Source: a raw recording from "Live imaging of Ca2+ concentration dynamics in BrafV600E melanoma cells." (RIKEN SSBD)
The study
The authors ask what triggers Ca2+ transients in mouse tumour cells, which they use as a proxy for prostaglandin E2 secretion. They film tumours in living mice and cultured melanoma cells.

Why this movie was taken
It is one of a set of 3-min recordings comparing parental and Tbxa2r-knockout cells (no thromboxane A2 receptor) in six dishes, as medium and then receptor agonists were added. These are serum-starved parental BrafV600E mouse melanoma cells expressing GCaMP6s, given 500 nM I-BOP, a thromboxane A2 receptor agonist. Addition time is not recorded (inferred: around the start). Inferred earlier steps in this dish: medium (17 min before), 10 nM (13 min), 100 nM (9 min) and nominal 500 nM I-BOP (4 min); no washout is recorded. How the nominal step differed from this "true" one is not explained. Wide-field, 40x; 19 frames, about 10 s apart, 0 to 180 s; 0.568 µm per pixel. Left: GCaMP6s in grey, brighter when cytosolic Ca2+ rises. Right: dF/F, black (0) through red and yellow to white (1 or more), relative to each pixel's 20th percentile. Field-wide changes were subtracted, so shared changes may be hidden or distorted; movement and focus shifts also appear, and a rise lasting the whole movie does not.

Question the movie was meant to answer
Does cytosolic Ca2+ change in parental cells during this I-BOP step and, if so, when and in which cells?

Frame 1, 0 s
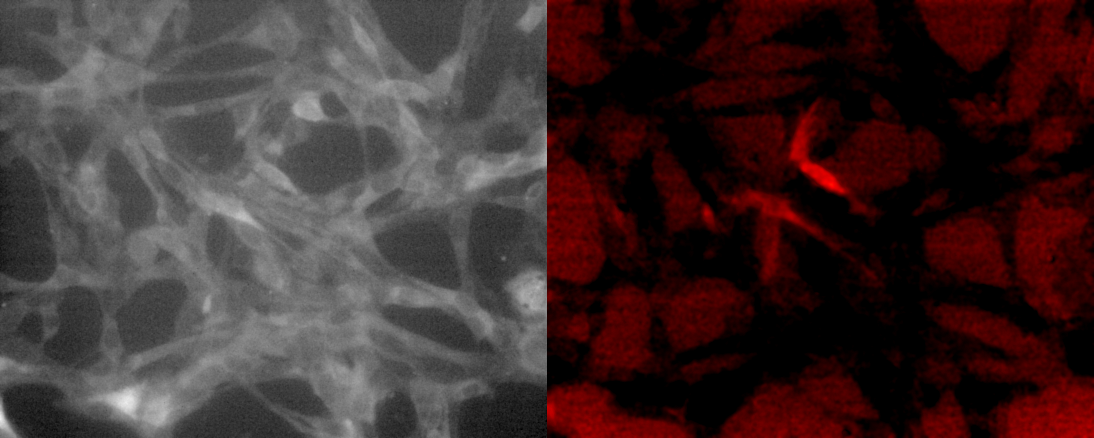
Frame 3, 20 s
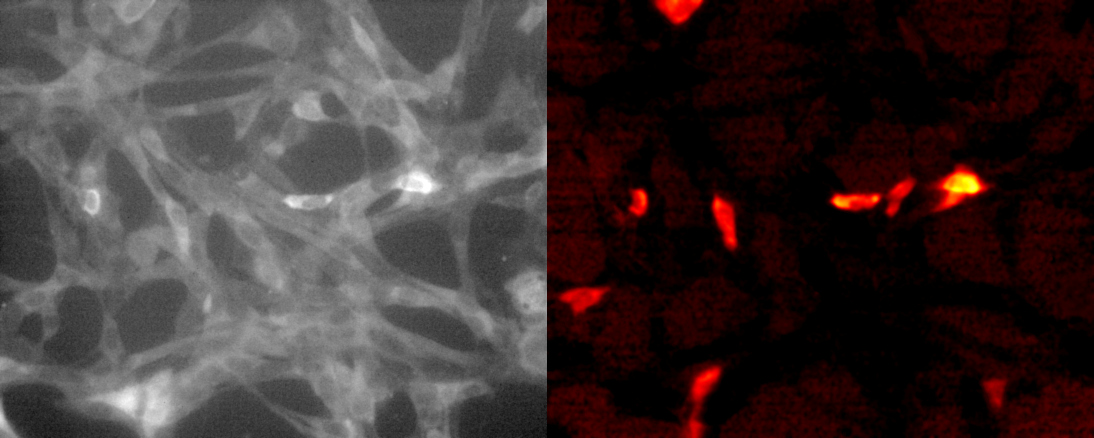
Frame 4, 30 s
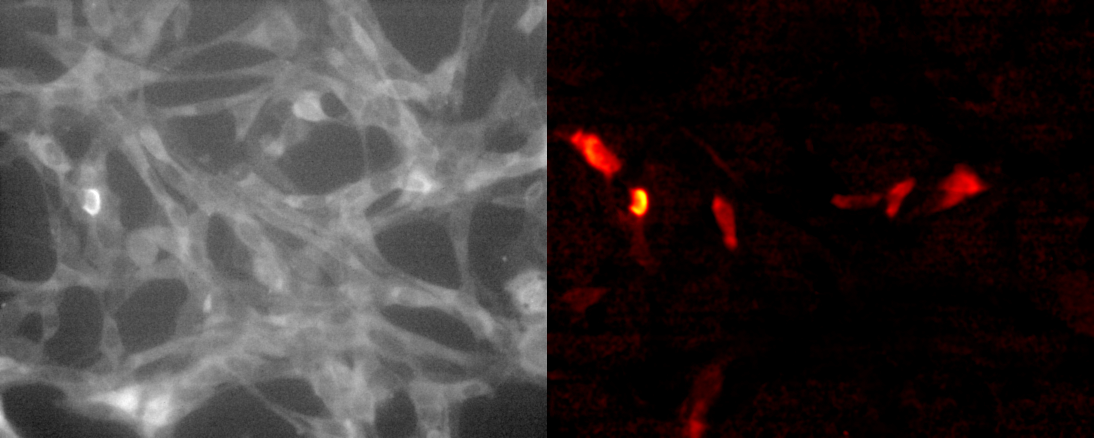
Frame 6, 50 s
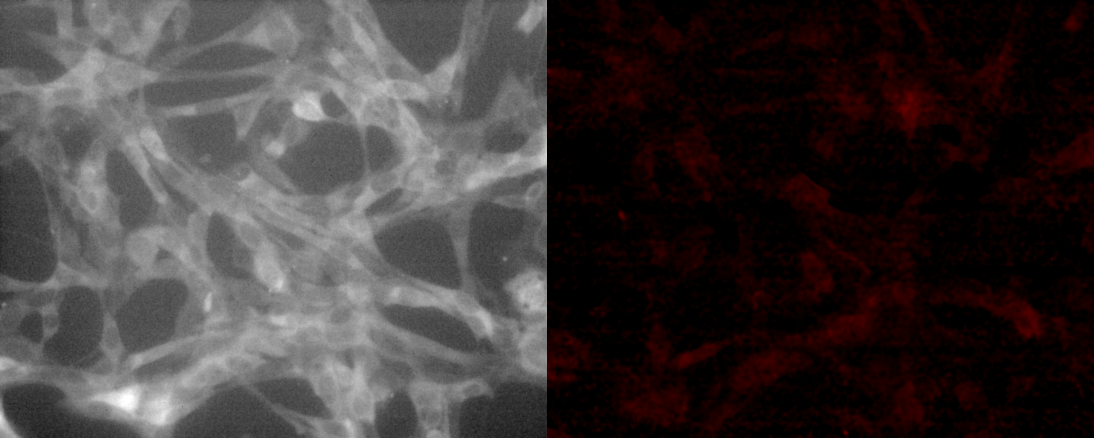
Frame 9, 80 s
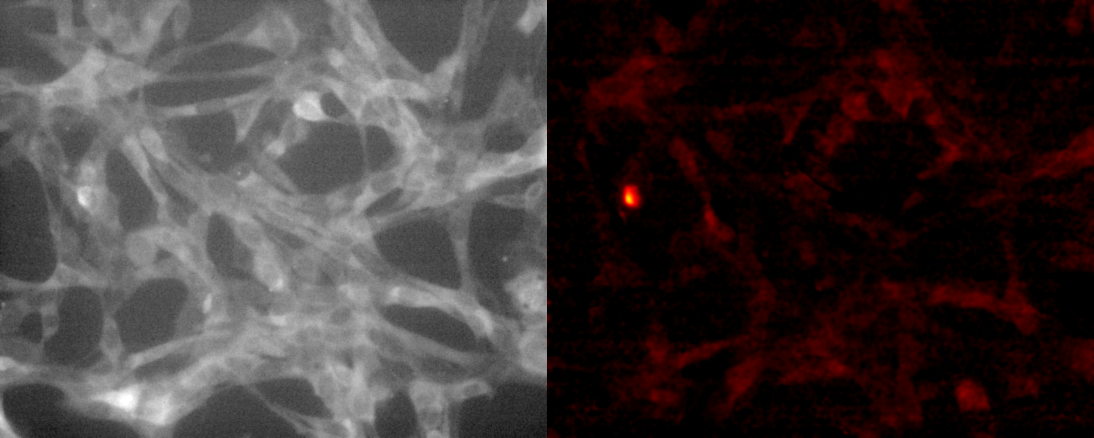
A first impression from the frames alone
Brief burst of sparse Ca2+ transients, already under way at the first frame and over by 40 to 50 s. The frames show a few cells raised at 0 s, new cells firing at 10 and 20 s, almost no new ones at 30 s, and the last transients faint at 40 s and gone by 50 s. Later strong firing is limited to isolated cells. Gq signalling normally causes transient ER release, so a short agonist pulse with rapid desensitisation is plausible. Only a minority fire despite a nominally high dose, which suggests unequal receptor level, prior desensitisation or unequal ER readiness. The start may precede the movie, and handling or medium flow during addition could also cause it.

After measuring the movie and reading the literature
Drug step starts with brief, scattered calcium flashes
In this dish 17 of 21 local calcium flashes began within the first 30 seconds and nearly all were over by 50 seconds; an early burst also appeared in the two other normal-cell dishes given this drug dose, though there it faded more slowly, and not in the plain-medium recording of the same dish.

What is missing comes first: there is no 500 nM knockout among the movies on offer, no vehicle or antagonist, no logged addition time, and one dish per condition. The cause of the burst is therefore inferred.

The burst itself is seen. Of 21 local transients in the grey panel, 17 begin in the first four frames and none in the next four; active area peaks at 2.7 % of the field at 20 s and falls to 0.03 % at 40 s. Excluding the first frame, 13 of 17 fall in frames 2-4. Transients copied into later frames are recovered, so the quiet is real. Binning and the 4 s exposure every 10 s can merge neighbours and hide faster events, but would not create a cluster at the start. The authors' subtraction does make gaps glow at 0-20 s, and my detector avoids that panel. Events are regions, so the share of cells responding was not measured.

An early burst repeats in both other parental dishes at 500 nM, each peaking at 20 s. Its quick ending does not: those dishes are still 3.3 and 2.1 % active at 40 s. WT3 medium, largely the same field, has no event of 200 px or more. Untreated WT2 has eight, unclustered. The knockout at 100 nM never exceeds 0.7 % of area, but its roughly three cell events all begin within 40 s. That speaks for some handling effect, and I put receptor-driven firing at about 70 %.

The rest of the interpretation is weaker. Rapid desensitisation is known for overexpressed human receptor, where a second dose is almost without effect (PMC2680961), but it does not explain why only this dish falls silent so soon, nor why WT1 responds strongly 11 min after 1 uM U46619. Responders are neither at gap edges nor clustered. 'Only a minority fire' holds for large local transients only: bright areas rise 1.46-fold here, which the dF/F panel removes. Medium alone rises 1.27-fold, and WT1 and WT2 end slightly below start, so this looks dish-specific and could be optical.

Agonist-evoked TP Ca2+ signalling is already known, and showing it in these cells is presumably what the experiment was for; the source paper could not be found or read. The remaining lead is persistence of responses through apparently unwashed doses, testable by following the same cells through every step with logged additions and a matched knockout.

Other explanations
1. Handling or flow at addition as the main cause: about 20 %. For: unlogged addition; about 3 of 3 cell events in KO are early. Against: 0 events of 200 px or more in WT3 medium; KO area never above 0.7 %. Medium is one movie, the first in its dish. 2. Spontaneous or leftover activity: about 6 %. For: no recorded washout; WT2 pre, with nothing added, has 8 events and 0.9 % peak area, more than the KO. Against: its onsets are not clustered (2 of 6 in frames 2-4, p = 0.26), while all three 500 nM dishes are. 3. Image artefact: below 3 %. Field subtraction makes gaps glow, but events are in the grey panel and my detector does not use the dF/F panel. 4. Ending by store depletion, or mixing/dilution of the added drop, rather than desensitisation: not distinguishable. 5. Field-wide slow Ca2+ rise hidden by subtraction, so that more than a minority respond: unresolved. It is not a consistent I-BOP effect: WT2 and WT1 end at 0.97x and 0.93x, and medium alone rises 1.27x in this dish.

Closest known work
Nearest opened: PMC2680961 (passages only). U46619 mobilises Ca2+ in HEK cells overexpressing human TPalpha; a second dose 15 min after the first, with washout, is almost abolished; similar desensitisation stated for I-BOP (data not shown). Same: TP agonist, Ca2+ rise. Differs: cell suspension, overexpressed human receptor, no single-cell view. What is left: sparse, early firing in melanoma cells, and responses after earlier unwashed doses. PMC4836367 (opened, passages): endothelial cells differ widely in sensitivity to acetylcholine and respond in clusters at low dose, tied to receptor expression; same kind of heterogeneity, but other cell and agonist, and no clustering found here. PMC10945702 (opened, passages): Ca2+ transients trigger PGE2 discharge in MDCK cells and are mentioned as frequent in melanoma tissue; no thromboxane agonist in the passages returned. PMC11496778 and PMC13039517 (search abstracts only, not opened): Ca2+-driven PGE2 discharge; TP bound to I-BOP with Gq.

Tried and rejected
Gap-edge enrichment and spatial clustering: none. Lamp flicker as sole cause of the field-wide rise: flicker is 4-5 % and the rise has a different intercept and larger residuals; focus or optics remain possible. The first WT2 pre count (39 events) was mostly drift of about 3 px; after registration it is 13, or 8 of 200 px or more. The first KO count (9) included debris and edge pixels; 6 after registration and edge removal, of which a moving bright particle at frame 1 and another at frame 14 are not cells. In the earlier draft I said WT3 medium had 2 events; both are small spots and at threshold 0.2 there are 12 weak ones spread through the movie.

